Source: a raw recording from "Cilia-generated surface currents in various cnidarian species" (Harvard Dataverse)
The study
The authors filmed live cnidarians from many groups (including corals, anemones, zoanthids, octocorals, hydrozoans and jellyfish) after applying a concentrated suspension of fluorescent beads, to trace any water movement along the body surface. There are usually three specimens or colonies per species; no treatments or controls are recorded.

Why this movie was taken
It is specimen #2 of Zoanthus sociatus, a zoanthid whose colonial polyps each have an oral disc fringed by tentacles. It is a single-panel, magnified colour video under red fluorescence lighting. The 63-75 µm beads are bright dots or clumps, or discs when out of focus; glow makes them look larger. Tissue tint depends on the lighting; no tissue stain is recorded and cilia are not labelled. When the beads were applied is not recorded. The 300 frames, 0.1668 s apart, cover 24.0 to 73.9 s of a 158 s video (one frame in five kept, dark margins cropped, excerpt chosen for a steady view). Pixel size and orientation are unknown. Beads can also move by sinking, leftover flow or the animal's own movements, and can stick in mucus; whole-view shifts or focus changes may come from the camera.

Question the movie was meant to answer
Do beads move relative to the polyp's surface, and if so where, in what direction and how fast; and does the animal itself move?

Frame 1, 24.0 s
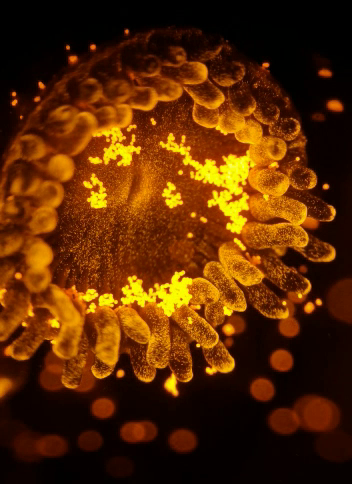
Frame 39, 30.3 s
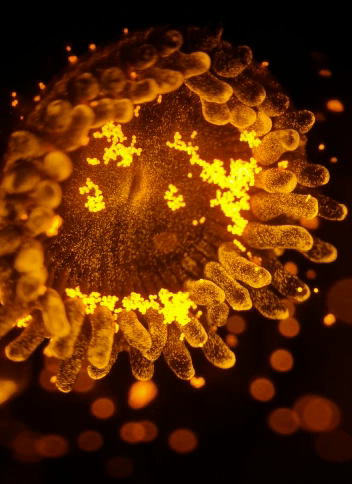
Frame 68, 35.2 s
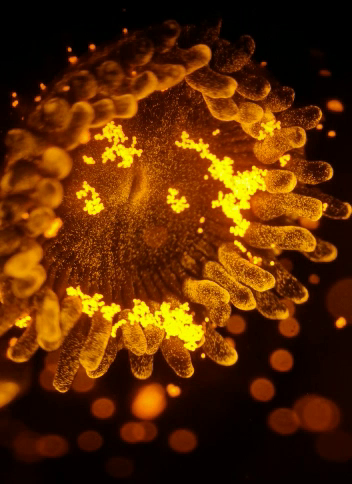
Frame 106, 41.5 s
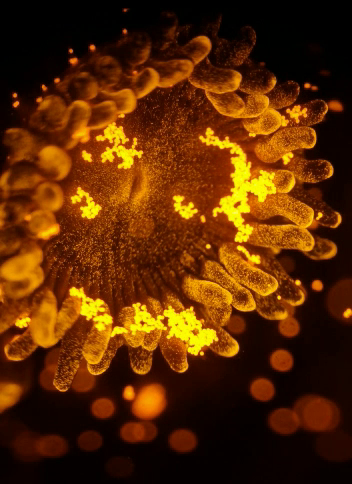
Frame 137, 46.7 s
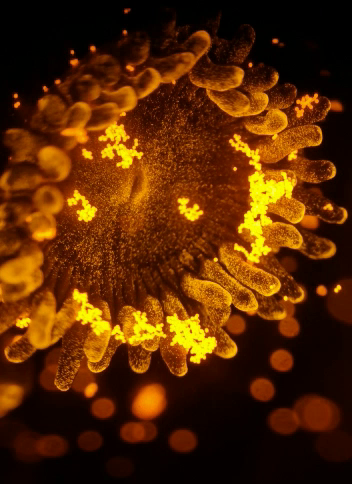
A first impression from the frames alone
Surface transport seems to diverge from a point offset from the mouth. Seen: outward motion is not symmetric about the mouth. The lone pair crossing undeformed disc (about 28-41 s) runs toward the loaded margin at a large angle to the mouth-to-bead radius, roughly 40 degrees by eye. The clump on the loaded side and the smaller clump across the mouth both veer toward the same side of the polyp. The large clump across the mouth first edges slightly inward. Inference: radial clearing plus a uniform component, or a ciliary divergence centre near the large clump rather than at the mouth, would explain fast, slow and reversed clumps together. Gravity on a tilted disc is the main rival. The uniform part points roughly opposite to the drift of suspended beads, so bulk water flow is a poor explanation for it.

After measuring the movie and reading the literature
Beads spread from a point beside the mouth
In three films of two zoanthid polyps, beads swept outward over the mouth disc follow a pattern shifted to one side, so they seem to spread from beside the mouth; the cause is untested and could be a leaning, curved disc, gravity or the animal's own currents.

What could not be tested comes first. Nobody rotated a polyp or stopped its cilia, and disc slope and curvature are unknown. The cause of the asymmetry is therefore inferred.

What is seen: a Zoanthus sociatus polyp clears beads outward, but not symmetrically about its mouth. The disc is nearly still. Both small clumps flanking the mouth veer toward the lower side of the image, by up to 44 and 35 degrees; the large clump above it creeps about 2 px inward, then outward. Fits to all beads put the zero-velocity point roughly 40-50 px up-left of the mouth over the whole movie, although by direction alone it is no longer above the mouth in the last third. One detail was wrong: the 'pair' does not travel. One bead runs about 43 degrees off the radius while the doublet beside it pivots in place.

The bias appears in 3 of 3 testable movies, which are only 2 polyps in similar poses; a fourth movie was not testable.

The first reader's idea of radial clearing plus a uniform drift fits partly. The added drift has a similar image direction in 3 of 3 movies (62-82 degrees below image right), and large clumps have a more distant centre than small ones in 3 of 3. Gravity on a leaning disc would do this, and is my leading guess at about 45%. But several measurements oppose one constant drift: the bias grows with bead speed in 3 of 3 movies; a swirl term remains in 2 of 3; tangential R2 is only 0.25-0.45; and radial gain falls with clump size in 2 of 3 movies, not in the main one.

The other idea, a ciliary source near the large clump, is not supported: near the mouth the fitted centre returns to within 5-13 px in 2 of 3 movies. In the main movie it stays 32-49 px away, so the idea is not excluded.

Could projection or processing have made it? A flat tilted disc cannot shift the centre, but a curved leaning one can. Tissue lines argue against that in specimen 2 and for it in specimen 3, and are poorly resolved; two methods disagree. The main movie is a 50 s excerpt of 158 s with margin clumps partly moved by opening tentacles, so the fitted offset is not a fixed property of the polyp. Binning limits but does not remove the weight of large clumps.

The nearest paper, PMC13111671, already reports outward stellar currents in this species. What may be new is only the measured one-sided offset; its figures were not available and might show it.

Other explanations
1. Curved, leaning disc or raised mouth seen in projection (about 25%). For: bias grows outward and with speed; in specimen 3 tissue lines are offset (-32,-24)+-(10,11) and flow differs from them by only 16 deg median. Against: in specimen 2 tissue-line centres are (-13,2)+-(7,5) and (10,-14)+-(16,8), not the flow offset; flow differs from local tissue lines by 48 and 21 deg, and flow and tissue deviations correlate negatively (rho -0.45, -0.65), only 39 and 18 bins. Structure-tensor fit disagrees: tissue (8,-74)+-(10,19..25) in the second take, so tissue lines are poorly resolved. A flat disc cannot do it: affine foreshortening keeps lines through the mouth.
2. Biased ciliary field or displaced source (about 15%). For: main near-mouth fit stays offset, isotropic (5,-32) and direction-only (0,-49); offset lies roughly beyond the slit's upper end in two polyps; swirl. Against: offset wanders over time, differs by clump size, and within 45 px falls to 11-13 px (second take) and 5-6 px (specimen 3) in 2 of 3 movies.
3. Bulk or residual water flow (about 10%). Against: the single suspended bead drifts up-left. For: its height is unknown, so recirculation is open.
4. Clump adhesion and tentacle opening (contributor). The doublet stays while its neighbour travels; margin clumps ride unfolding tentacles.

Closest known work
PMC13111671 (opened, passages): nearest. Same species and dataset, same outward current. Left as possibly new: the measured one-sided offset of the bead field from the mouth, its dependence on clump size, and its repeat in 2 polyps; its unseen figures may already show the offset. Not opened, search openings only: PMC13319206 (black coral ciliary flow), PMC7200650 (coral ciliary vortices, vertical mixing), PMC8419960 (siphonoglyph symmetry in an anemone; possible anatomical basis for rival 2), PMC8795188 (particle clearing in Stylophora).

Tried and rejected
Camera or tissue motion as the cause: too small. First structure-tensor tissue fit: recovered planted centres but scattered on real tissue; elongated filters recovered a planted mouth centre within about 2.5 px but cover few sectors. Affine and direction-only centres disagree in specimen 3, (-44,-22) against (-3,-27). Tracks of the second single bead and the doublet later jumped onto clumps and only the early parts are used. Specimen 1: floating clumps, camera jumps, not fitted. Not run: rotation to gravity, three-dimensional disc shape, measured disc slope, ciliary arrest. Searches found no displaced divergence centre, in an open-access index only.

